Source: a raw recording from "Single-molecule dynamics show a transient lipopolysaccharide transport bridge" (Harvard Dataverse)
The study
The authors film single dye-labelled subunits (LptA to LptE) of the machine that carries lipopolysaccharide (LPS) from the inner to the outer membrane, in bacteria (inferred to be live Escherichia coli), by TIRF, which lights only the cell side next to the coverslip.

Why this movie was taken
It is one of many recordings collected to follow and compare subunit motion across conditions. This one is an untreated control for inhibition of LpxC (LPS synthesis). Yellow to white: LptB, the cytoplasmic ATPase of the inner-membrane complex (subunit inferred from strain numbers; tag and dye unknown). Blue: cell bodies from one inverted phase-contrast still taken about 48 s earlier, repeated in every frame; it cannot show change and may be offset. 150 frames, 0.10 s apart (0 to 15.2 s), the start of a 51 s recording; no stimulus. Spot-rich 30.7 µm crop, 0.080 µm per pixel, lightly smoothed, static background subtracted, fixed contrast (brightest objects saturate), no bleach or drift correction. Spots are diffraction-limited, may vanish by bleaching, blinking or leaving the lit zone, and some may be dye on the glass. Brightness and spot counts are not comparable between movies.

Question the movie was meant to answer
How do labelled LptB molecules behave over time in cells without the inhibitor, as a reference for treated cells?

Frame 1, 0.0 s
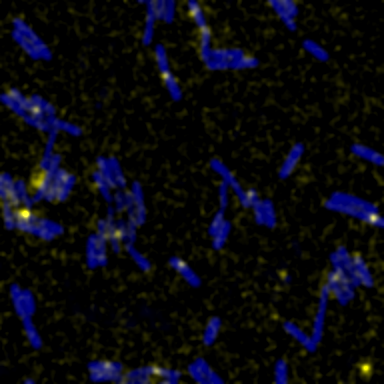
Each rod-shaped cell makes LPS at its inner membrane and must move it across the periplasm to the outer membrane. LptB works on the cytoplasmic side: from other work, two LptB subunits bind LptF and LptG, and their ATP hydrolysis drives LPS out of the inner membrane and, through LptC, onto a bridge of LptA that reaches LptD and LptE in the outer membrane (PMC8727689). An LptB complex docked to a bridge should be held nearly in place, whereas an unbridged one should drift in the inner membrane, so LptB's motion can report on the machine's assembly. With LpxC uninhibited, these cells should be supplying LPS normally, which makes them the reference.

Labelled LptB is sparse: compact spots lie over a few cells, such as one partway along a two-cell chain, while many cells have none. The outlines sit about 0.6 µm off the cells' own faint glow, so a spot just outside an outline may still be inside a cell. The broad patch beside one cluster may therefore be several LptB in its cells, and the brightest spot, in another cluster, may hold several dyes. The isolated spot far from any cell is probably dye on glass. One frame cannot separate held from mobile LptB; persistence and displacement will.

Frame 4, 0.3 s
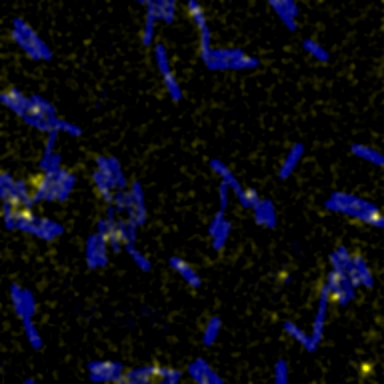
At least two populations of LptB behaviour may be present, but 0.3 s is too short to assign them. Several LptB spots persist nearly in place in every frame, including those in the branched cell group, in the upper-left cluster, at midcell in the short single cell and near the end of the right-hand group, where the field cuts it off. LptB held in bridged complexes would do this, but an inner-membrane complex diffusing slowly might also move only a few tenths of a micrometre in this time.

The LptB signal in the two-cell chain instead dims after 0.1 s, with a slight shift along the cell. A spot grows at the edge of the right-hand cluster, faint at 0.2 s and clear at 0.3 s. LptB could be slowing or entering the lit zone there, while the loss could be departure, blinking or bleaching.

The off-cell spot left of that cluster fades and returns at the same place, so reappearance alone need not mean LptB movement or binding.

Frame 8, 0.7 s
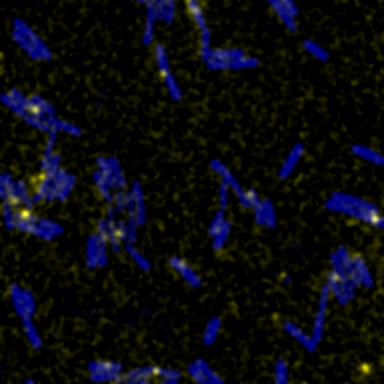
The LptB in the two-cell chain is mobile over this interval. Its spot becomes clear again by 0.4 s and by 0.7 s lies roughly half a micrometre closer to the junction between the cells. If this is the same molecule, its earlier dimming was not permanent bleaching. The shift fits an inner-membrane complex wandering without a firm hold on a bridge, though one short track cannot separate diffusion from directed motion or exclude a second molecule.

Other LptB stays nearly in place, in the branched group, in the upper-left cluster and near the end of the right-hand group, where intensity flickers without clear travel. This strengthens the case for a slow or held population, although dye stuck to the glass would look similar.

The spot at the lower edge of the right-hand cluster shifts slightly, weakens at 0.6 s and is gone at 0.7 s; another at the outer end of the upper-left cluster also vanishes while its neighbour remains. Release from a complex, blinking, bleaching or exit from the lit zone could each explain these losses.

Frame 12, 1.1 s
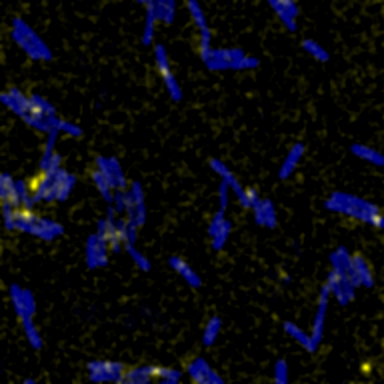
LptB in the two-cell chain now lingers near the cell junction, after its earlier half-micrometre shift, moving no more than about 0.3 µm over 0.4 s. Capture by a bridge could slow an inner-membrane complex in this way, but random diffusion can also produce so short a pause.

LptB signal at the outer end of the upper-left cluster returns at 0.8 s, persists to 1.0 s and fades again at 1.1 s. Its earlier loss therefore need not mean bleaching or release; blinking, or exchange between molecules, is possible. Its neighbour holds position throughout. The spot at the end of the right-hand group dims at 0.9 to 1.0 s and recovers in place, again more like blinking than travel.

The patch beside a cluster resolves into at least two LptB signals, up to a micrometre apart. One keeps its site within about 0.1 µm; another shifts a few tenths of a micrometre and is brightest at 1.1 s. Given the outline offset, these are probably held and mobile LptB in the cluster's own cells, although labelled debris is not excluded.

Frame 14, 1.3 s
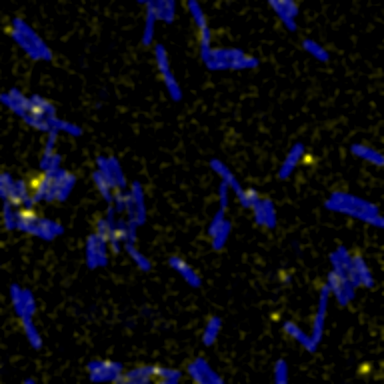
Two labelled LptB signals are lost within 0.2 s. In the two-cell chain, LptB dims near the junction at 1.2 s and is nearly undetectable at 1.3 s, so its pause there was not lasting capture that stayed visible. At the end of the right-hand group, LptB dims, shifts perhaps 0.3 µm inward, then disappears. That late shift slightly weakens its case as a firmly held complex, although dim spots are poorly located. Bleaching, blinking or departure from the lit zone could explain either loss, so neither gives a binding lifetime.

LptB in the branched group and in the upper-left cluster stays in place despite flicker, now for over a second, as bridge-held complexes could. So does LptB low in the central cluster, which has kept its site within about 0.1 µm since the start and brightens here without moving.

A bright spot appears abruptly at 1.3 s beside a single cell, about a micrometre outside its envelope. It is probably dye or debris reaching the glass, as an inner-membrane complex should lie within the cell.

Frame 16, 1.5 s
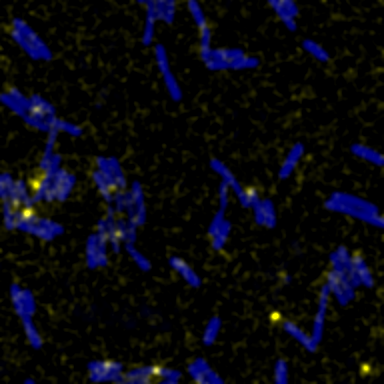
LptB in the branched group and in the upper-left cluster again keeps its place, though the former begins a slight shift at 1.5 s and the latter dims. Continued confinement fits complexes held by LptA bridges, but bleaching or blinking could explain the dimming, so it need not mean release.

LptB low in the central cluster also stays put as it weakens. A second signal appears in the upper cells of that cluster at 1.4 s and remains, fainter, at 1.5 s. It is too far away and too sudden to be assigned to the same molecule; another LptB may have slowed, entered the lit zone or left a dark state. In the short single cell, LptB dims at 1.5 s but stays at one site, which lies near midcell once the outline offset is allowed for.

The off-cell spot that appeared at 1.3 s is almost gone by 1.4 s, so any contact with the glass was brief, or its dye blinked. The one near the end of the V-shaped chain dims, then brightens strongly in place, showing how much intensity can change without cellular binding.

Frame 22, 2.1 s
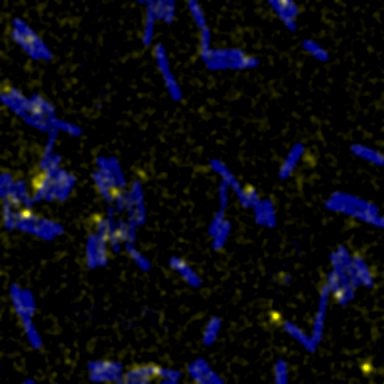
LptB in the branched group changes site: by 1.7 s it lies about 0.4 µm from where it had been since the start, and it stays within about 0.1 µm to 2.1 s. A complex that drifts and is caught again would do this, but so would one dye going dark as another nearby becomes visible.

LptB in the lower part of the right-hand cluster comes into view at 1.7 s and keeps its place within about 0.2 µm through 2.1 s, weakening at 2.0 s. No approach track shows whether it was captured, slowed or left a dark state.

In the upper-left cluster LptB brightens again in place, so its dimming by 1.5 s was neither bleaching nor release, and a second signal appears at the outer tip from 2.0 s. LptB at midcell in the short single cell stays put. In the upper cells of the central cluster, LptB disappears around 1.7 to 1.9 s and is back within about 0.3 µm by 2.1 s, as blinking or slow movement would give. Lower in that cluster, extra signals appear at differing positions, perhaps mobile LptB, but too brief to link. In the patch, one LptB keeps its site while another wanders a few tenths of a micrometre.

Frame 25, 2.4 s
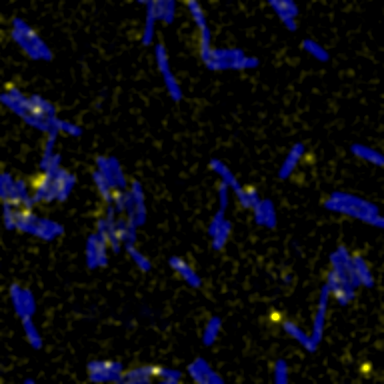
LptB continues to divide into complexes that keep their place and signals that do not last. In the upper-left cluster LptB stays within about 0.1 µm and looks compact again at 2.4 s, after more than two seconds at one site. LptB in the lower right-hand cluster has now held for about 0.7 s since it appeared, so capture by an LptA bridge becomes a little more plausible, though slow diffusion is not excluded. LptB in the upper part of the central cluster also stays put.

In the small isolated cell group beyond the upper-left cluster, a faint LptB signal shifts roughly 0.4 µm over 0.3 s, mostly in one direction, and weakens. This may be an unbridged complex diffusing in the inner membrane, but it is dim and the track is short. The signal at the left edge of the central cluster stretches at 2.2 s and is gone by 2.3 s, probably through movement out of the lit zone, blinking or bleaching.

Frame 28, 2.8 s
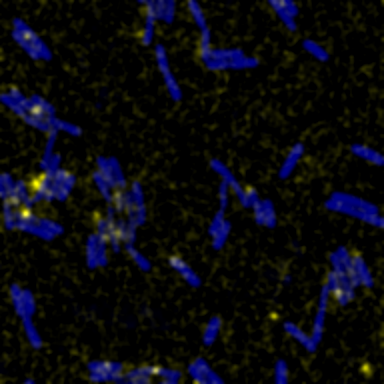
A second, mobile LptB appears in the short single cell. LptB at midcell stays within about 0.1 µm, as it has since the start, while another signal emerges about 0.5 µm away at 2.7 s and lies about 0.7 µm from it, toward one pole, at 2.8 s. The held signal dims in that frame but does not move. A bridged and an unbridged complex in one cell would look like this, though neither the bridge nor the second molecule's origin is visible.

In the isolated cell group beyond the upper-left cluster, LptB brightens and becomes compact by 2.7 s after its recent shift. Its weakening was therefore not a final loss, if this is the same molecule; slowing or better focus could explain the recovery.

Inner LptB in the upper-left cluster keeps its place, and LptB in the lower right-hand cluster stays within about 0.3 µm, now for about 1.1 s. In the central cluster, the upper signal spreads and is hard to place from 2.6 s, unlike a firm hold, whereas LptB low down only dims at its site.

The off-cell spot near the V-shaped chain dims sharply at 2.8 s while LptB in the left-hand cluster stays bright, so such losses do not reflect a field-wide drop in illumination.

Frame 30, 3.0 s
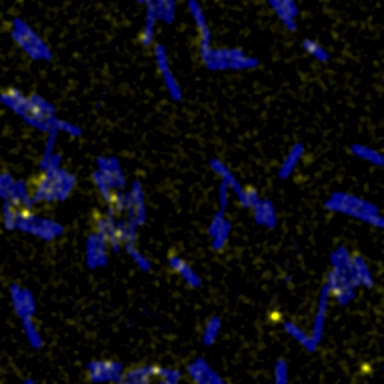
LptB at the outer tip of the upper-left cluster is mobile: it dims at 2.8 s and by 2.9 s is compact roughly half a micrometre further into the cluster, while its inner neighbour stays put. An unbridged complex wandering in the inner membrane could do this, if it is one molecule.

In the short single cell, the mobile LptB continues toward the pole, about a micrometre from the held one at 2.9 s, and fades by 3.0 s. It appears just past the drawn tip, but the outline offset places it inside the cell. LptB at midcell has not moved.

In the central cluster the upper signal is compact again by 2.9 s and shifts roughly 0.4 µm by 3.0 s, so it is not clearly held; the lower one brightens at its site. LptB in the lower right-hand cluster has drifted about 0.3 µm since 2.7 s, so after 1.3 s in view it looks slow rather than firmly held. In the isolated group LptB fades out in place by 3.0 s, by bleaching, blinking or departure. LptB newly visible in a previously dark short cell has no approach track.

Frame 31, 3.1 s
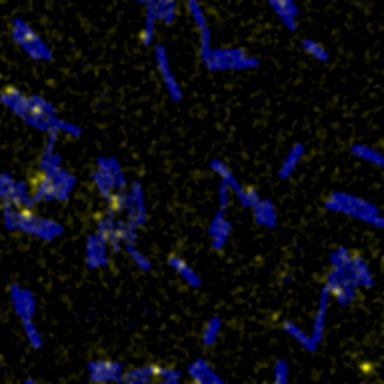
LptB signals switch on and off within one 0.1 s frame, too fast for most of these changes to be read as binding or release. In the isolated cell group beyond the upper-left cluster, LptB is compact again at 3.1 s near where it faded, so that loss was probably a dark state or brief defocus, not bleaching, unless a second molecule replaced it. The signal in the previously dark short cell fades instead, leaving no sign of lasting capture. The off-cell spot near the end of the V-shaped chain also almost vanishes in this step, although it has no envelope to bind.

In the central cluster, the upper LptB signal stretches over a few tenths of a micrometre, as a complex moving during the exposure or two nearby dyes could; the lower one dims in place. LptB stays at the inner site of the upper-left cluster, while its outer neighbour shifts by about 0.3 µm. At midcell in the short single cell LptB also keeps its site, now for three seconds. These persistent sites remain the better candidates for bridge-held complexes.

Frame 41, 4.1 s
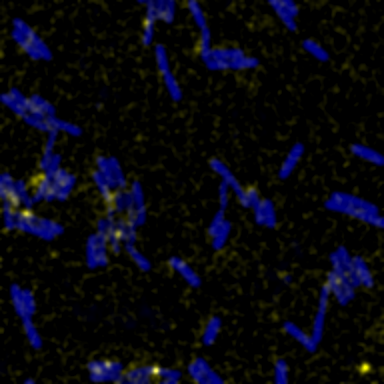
Two LptB signals that had stayed in view for seconds are lost in this interval, with no track leading away from either. In the lower right-hand cluster, LptB stays within about 0.1 µm from 3.1 s, after its slow drift, and fades by 3.6 s, about 1.9 s after it appeared. In the upper-left cluster, the inner LptB is bright at 3.3 s, but only diffuse signal remains from 3.4 s; its outer-end neighbour fades later, by about 3.9 s. Release from a bridge into fast diffusion would blur LptB this way, but bleaching or blinking could look the same, so visible duration is not a binding lifetime.

LptB low in the central cluster stays compact within about 0.1 µm and outlasts these losses, as do LptB in the branched group and at midcell in the short cell, making these better candidates for held complexes. The upper central signal settles within about 0.2 µm from 3.4 to 3.8 s, then weakens and shifts by half a micrometre by 4.1 s, more like a brief pause than a lasting hold. At 4.1 s, an elongated signal emerges in the left-hand cluster beside its persistent bright spot, perhaps mobile LptB or several dyes; that spot's stability argues against a general loss of illumination.

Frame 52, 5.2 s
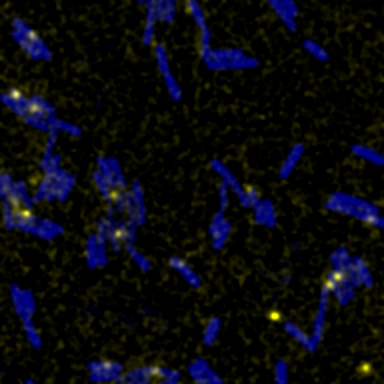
LptB returns to sites that had gone dark, so those sites stay in use or their dyes were only temporarily dark. In the upper-left cluster, compact LptB reappears at the inner site by 4.7 s, more than a second after its loss, and persists; LptB at the outer end returns at 5.2 s. Recovery near the same places favours blinking or occupancy by another complex over bleaching of a lone dye.

In the lower right-hand cluster, LptB sharpens at 4.7 s, brightens in place by 5.0 s, and is joined by a second signal about 0.9 µm away. Both could be complexes captured by bridges, but no approach track is visible.

At the end of the right-hand group, LptB reappears by 4.5 s, flickers, then shifts roughly 0.5 µm inward between 4.8 and 5.2 s, more like slow diffusion than firm holding. Low in the central cluster, LptB remains confined despite dimming, still the strongest held candidate there. The off-cell spot again switches on, off and on, cautioning against reading reappearance as binding.

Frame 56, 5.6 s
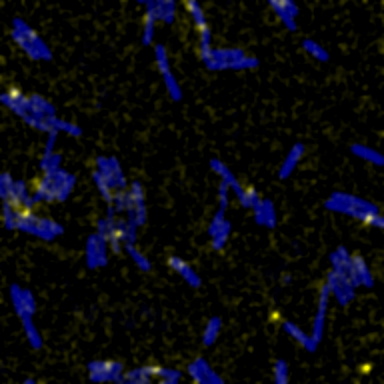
Several compact LptB signals end within 0.4 s, one after another. In the lower right-hand cluster, the more inward LptB dims at 5.3 s, while the outer one stays bright until 5.4 s; both are nearly gone at 5.5 s and absent at 5.6 s. The outer signal was too brief to support the stable capture I considered at 5.2 s. LptB in the upper part of the central cluster is lost at 5.4 s, and the inner site in the upper-left cluster at 5.5 s. None leaves a visible track, so bleaching, blinking, or release into fast diffusion all remain possible.

LptB low in the central cluster and at the outer end of the upper-left cluster keeps its place, as bridge-held complexes could. At the end of the right-hand group, LptB now stays within about 0.2 µm, dimming and recovering; its earlier inward drift has slowed, perhaps by capture or chance. In the slender chain leading to the L-shaped group, LptB appears abruptly at 5.6 s, without an approach track.

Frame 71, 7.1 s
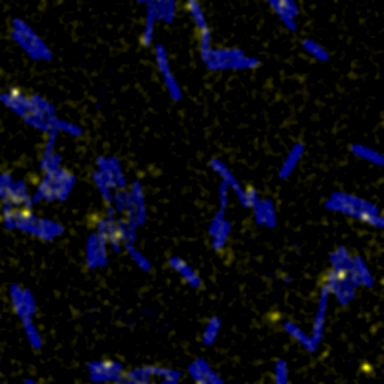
LptB at the end of the right-hand group now behaves more like a captured complex. After a last inward shift of about 0.3 µm by 5.9 s, it stays within roughly 0.15 µm until 7.1 s, brightest at 6.0 to 6.4 s and dimmer afterwards. An inner-membrane complex that drifts and then docks onto an LptA bridge would move this way, though a chance pause or a replacement molecule could too.

In the cell pair at the lower edge of the field, LptB that had kept one site within 0.1 µm since the start is lost by 6.9 s, over one or two frames and with no track. Abrupt loss is what bleaching of a single dye gives, so nearly seven seconds is only a minimum for that hold.

In the lower right-hand cluster, weak LptB signal is present from 5.8 s, becomes bright and compact by 6.5 s, shifts about 0.3 µm by 6.9 s, then stays to 7.1 s, but its early signal is too faint for a secure track. Other LptB is brief: in the slender chain it is lost from its new site by 6.1 s, and in the upper central cluster it appears at 6.0 s, drifts about half a micrometre and is gone by 6.9 s. LptB low in that cluster and at the outer upper-left end keeps its place.

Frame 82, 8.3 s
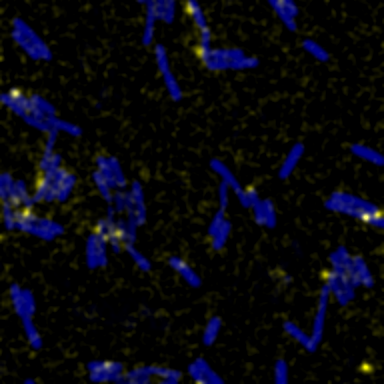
LptB at the end of the right-hand group stays within about 0.15 µm, so this complex, which drifted before 5.9 s, has now held one site for about 2.4 s. That strengthens capture by an LptA bridge over a chance pause. A second LptB signal appears about 1 µm further along at 8.2 to 8.3 s, with no approach track.

In the lower right-hand cluster, the LptB that seemed to be settling at 7.1 s is gone from its site by 7.2 s, so its hold was short. In the same frame a bright signal is present at the cluster's edge, about 1.3 µm away, and stays within about 0.1 µm to 8.3 s. Faint signal was already there at 7.1 s, and such a jump would be fast for an inner-membrane complex, so this is probably another molecule. The outline offset places it inside the cells, so it could be a held complex.

LptB persists at the outer upper-left end, in the branched group and low in the central cluster, despite flicker. Near the bend of the L-shaped group, a signal emerges around 8.0 s and has shifted slightly by 8.3 s, too late to classify.

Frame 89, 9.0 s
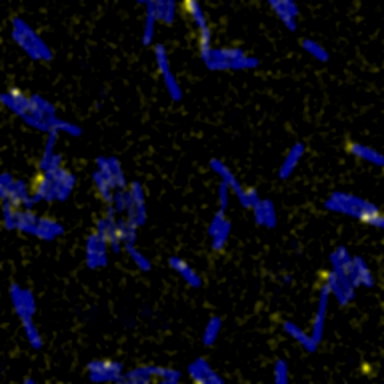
LptB near the bend of the L-shaped group is mobile. It is brightest at 8.6 s and moves up the slender chain, about 1 µm in all between 8.3 and 9.0 s, with frames in which it is stretched or fainter, as expected of an unbridged complex wandering in the inner membrane.

The long-lived LptB signal in the left-hand cluster is lost from its site: it weakens a little from 8.7 s, is still clear at 8.9 s and is undetectable at 9.0 s, with no track leaving. The last step, within one frame, fits bleaching of a remaining dye, though release into fast diffusion or exit from the lit zone is also possible.

In the neighbouring cluster, LptB at the former patch shifts over several tenths of a micrometre until 8.6 s, then stays within about 0.15 µm from 8.7 to 9.0 s, a possible but still short capture.

At the end of the right-hand group, LptB has now held one site for about 3.1 s, further supporting capture by an LptA bridge. Its neighbour vanishes at 8.4 s, returns by 8.7 s and lies about 0.8 µm away at 9.0 s. LptB low in the central cluster and at the outer upper-left end also holds, so illumination has not failed.

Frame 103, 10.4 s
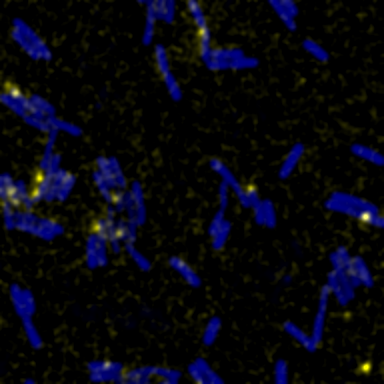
LptB in the slender chain slows after wandering. It lingers near its 9.0 s position until 9.4 s, moves on about 0.7 µm along the chain by 9.8 s, then stays compact within roughly 0.15 µm to 10.4 s. Capture by an LptA bridge could stop a drifting inner-membrane complex this way, but half a second is short. Another signal further up the chain was present at the same time and weakened, so more than one labelled LptB is involved.

At the end of the right-hand group, a second LptB draws in to within about 0.4 to 0.5 µm at 9.2 to 9.5 s and is gone by 9.6 s, while the held one stays at its site. A held complex with a passing second LptB explains this better than release.

LptB at the former patch keeps its site, now for about 1.7 s. In the central cluster, LptB low down is joined by one signal at the left edge that stays near its site from 9.5 s and one higher up that shifts about 0.4 µm. In the left-hand cluster, compact LptB appears at 9.9 s, about 1.7 µm from the site lost at 9.0 s, so probably another molecule; it shifts about 0.3 µm and then blurs, unlike a firm hold. The signal at the edge of the lower right-hand cluster is lost by 9.7 s without a track.

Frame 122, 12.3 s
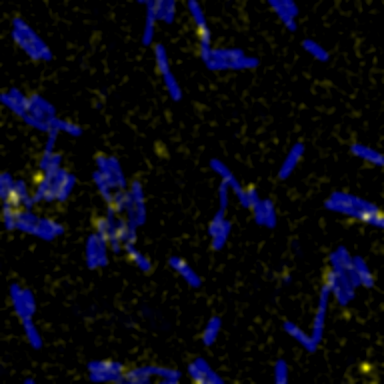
LptB in the slender chain now looks like a complex caught after wandering: it has stayed within roughly 0.15 µm from 9.8 to 12.3 s, despite flicker. Docking onto an LptA bridge becomes a better explanation than a brief diffusive pause, although replacement by another molecule is not excluded. LptB at the former patch beside the left-hand cluster likewise has kept its site for about 3.6 s since it settled. At the end of the right-hand group, LptB has kept its site for about 6.4 s, and another signal comes and goes from 11.8 s, 1 to 1.4 µm further along.

LptB in the left-hand cluster is compact again by 10.7 s and remains confined to 12.3 s, so the blurring I took at 10.4 s as unlike a firm hold was not its lasting behaviour; several dyes may contribute.

At the outer end of the upper-left cluster, bright LptB held for about 6 s is lost in one frame at 11.2 s without a visible track, as bleaching would give, though blinking or release could too. Low in the central cluster, LptB keeps its site and dims at 12.3 s; of its companions, the upper one fades by 10.9 s and the left-edge one wanders by up to about 0.9 µm. Faint LptB stays in the cell trailing from that cluster from 11.6 s.

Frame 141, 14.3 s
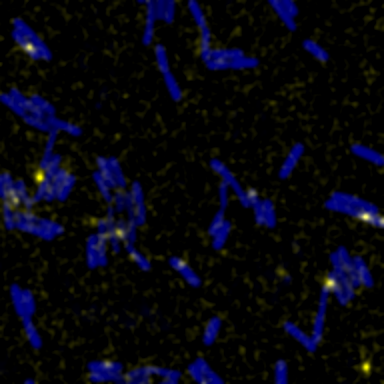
LptB in the slender chain loses its compact signal after about 2.5 s at one site: it weakens from 12.5 s, is faint and spread along the cell at 13.0 to 13.3 s and absent by 13.7 s, then reappears briefly at 13.8 to 13.9 s, about 0.8 µm back toward the bend. Release from a bridge into diffusion would look like this, but bleaching with another LptB nearby would too, so capture at 12.3 s was at most temporary.

In the branched group, LptB that had kept one site since 1.7 s, apart from brief dropouts, fades after 12.8 s. Compact signal returns at 13.6 s about 0.4 µm away, where LptB first lay at the start, and stays there. Two nearby docking sites, or two dyes blinking in turn, could explain this.

In the isolated group beyond the upper-left cluster, LptB appears abruptly by 12.5 s and stays within about 0.1 µm to 14.3 s, as a bridge-held complex could. At the edge of the lower right-hand cluster, LptB becomes bright at 13.4 s, dims, and is bright again by 14.0 s, moving within about 0.4 µm, so it is not firmly held.

At the end of the right-hand group, LptB has kept its site for about 8.4 s. Low in the central cluster, LptB again brightens in place, so its dimming at 12.3 s was not lasting release.

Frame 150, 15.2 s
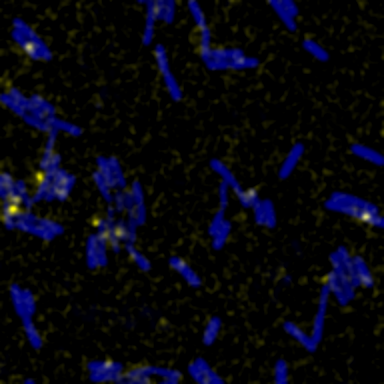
LptB at the end of the right-hand group still holds its site, now for about 9.3 s, as a complex docked on an LptA bridge would. Its outward neighbour is gone by 14.5 s. LptB in the isolated group stays put for about 2.7 s, LptB at the former patch for about 6.5 s, and LptB low in the central cluster also holds.

Settling was brief at the edge of the lower right-hand cluster: LptB is bright until 14.6 s, shifts about half a micrometre outward by 14.8 s and is lost by 14.9 s, so it did not show lasting capture. In the leftmost cluster, a compact signal brightens from 14.9 s about 0.8 µm from one still present, so a second labelled LptB has probably appeared; the outline offset places it inside the cells.

The isolated bright spot far from any cell, fixed since the start, vanishes by 14.6 to 14.7 s. Dye on the glass can thus be immobile for many seconds and then disappear, just as some LptB in cells does.

Overall, these uninhibited cells show LptB held for seconds alongside mobile or brief LptB, probably bridged and unbridged complexes. Blinking and glass-bound dye prevent reading fractions or binding lifetimes from these spots.

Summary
LPS made at the inner membrane is carried to the outer membrane by the Lpt machine. From other work, LptB hydrolyses ATP on the cytoplasmic side, driving LPS out through LptF and LptG onto an LptA bridge. In these uninhibited cells, labelled LptB showed both holding and wandering. LptB low in the central cluster and at midcell in the short single cell kept their sites within about 0.1 µm from 0.0 to 15.2 s, despite flicker; in the short cell a second LptB moved toward a pole at 2.7 to 3.0 s. LptB in the two-cell chain moved about half a micrometre by 0.7 s, then was lost at 1.3 s. LptB in the branched group shifted 0.4 µm by 1.7 s, then held until about 12 s. LptB at the end of the right-hand group drifted inward from 4.8 to 5.9 s, then kept its site for about 9.3 s. LptB in the slender chain wandered from about 8.0 s, held from 9.8 to about 12.4 s, and left that site. Held LptB is probably docked to bridges and mobile LptB unbridged, but the movie shows only motion, not the bridges or LPS transport.

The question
Partly. Without inhibitor, labelled LptB behaves in at least two ways: some stays within about 0.1 to 0.2 µm for seconds, and some moves several tenths of a micrometre or appears only briefly. Holding is clearest low in the central cluster and at midcell in the short cell (throughout), in the branched group (1.7 to about 12 s), at the end of the right-hand group (5.9 to 15.2 s) and at the former patch (8.7 to 15.2 s). Mobility is clearest at 0.1 to 0.7 s in the two-cell chain and at 8.3 to 9.8 s in the slender chain. Several holds end within one or two frames, as bleaching would give, so they are minimum durations. Blinking, fast molecules that blur, and dye on glass also prevent bound fractions or lifetimes being read by eye. With no treated cells here, the movie cannot show what LpxC inhibition changes.

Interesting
1. LptB returned to sites that had gone dark, such as the inner upper-left site (dark from 3.4 s, back by 4.7 s), and in the branched group to its first site 0.4 µm away (13.6 s). A lasting bridge might accept successive complexes, but blinking is at least as likely. Confidence is low; compare dark times in fixed cells, and image LptB in two colours.

2. LptB drifted and then held at the end of the right-hand group, in the slender chain and at the former patch, perhaps docking, with possible later release in the chain. The movement is moderately certain, the docking less so. Track LptB with LptA labelled in a second colour, and test whether LptA depletion shortens holds.

3. LptB signal recurred over most clusters, while three isolated cells never showed a compact spot. Labelling or LptB content may differ between cells, though sparse labelling and the larger area of clusters could explain it. Confidence is low; count molecules per cell area over many cells, with a second, denser label for total LptB.

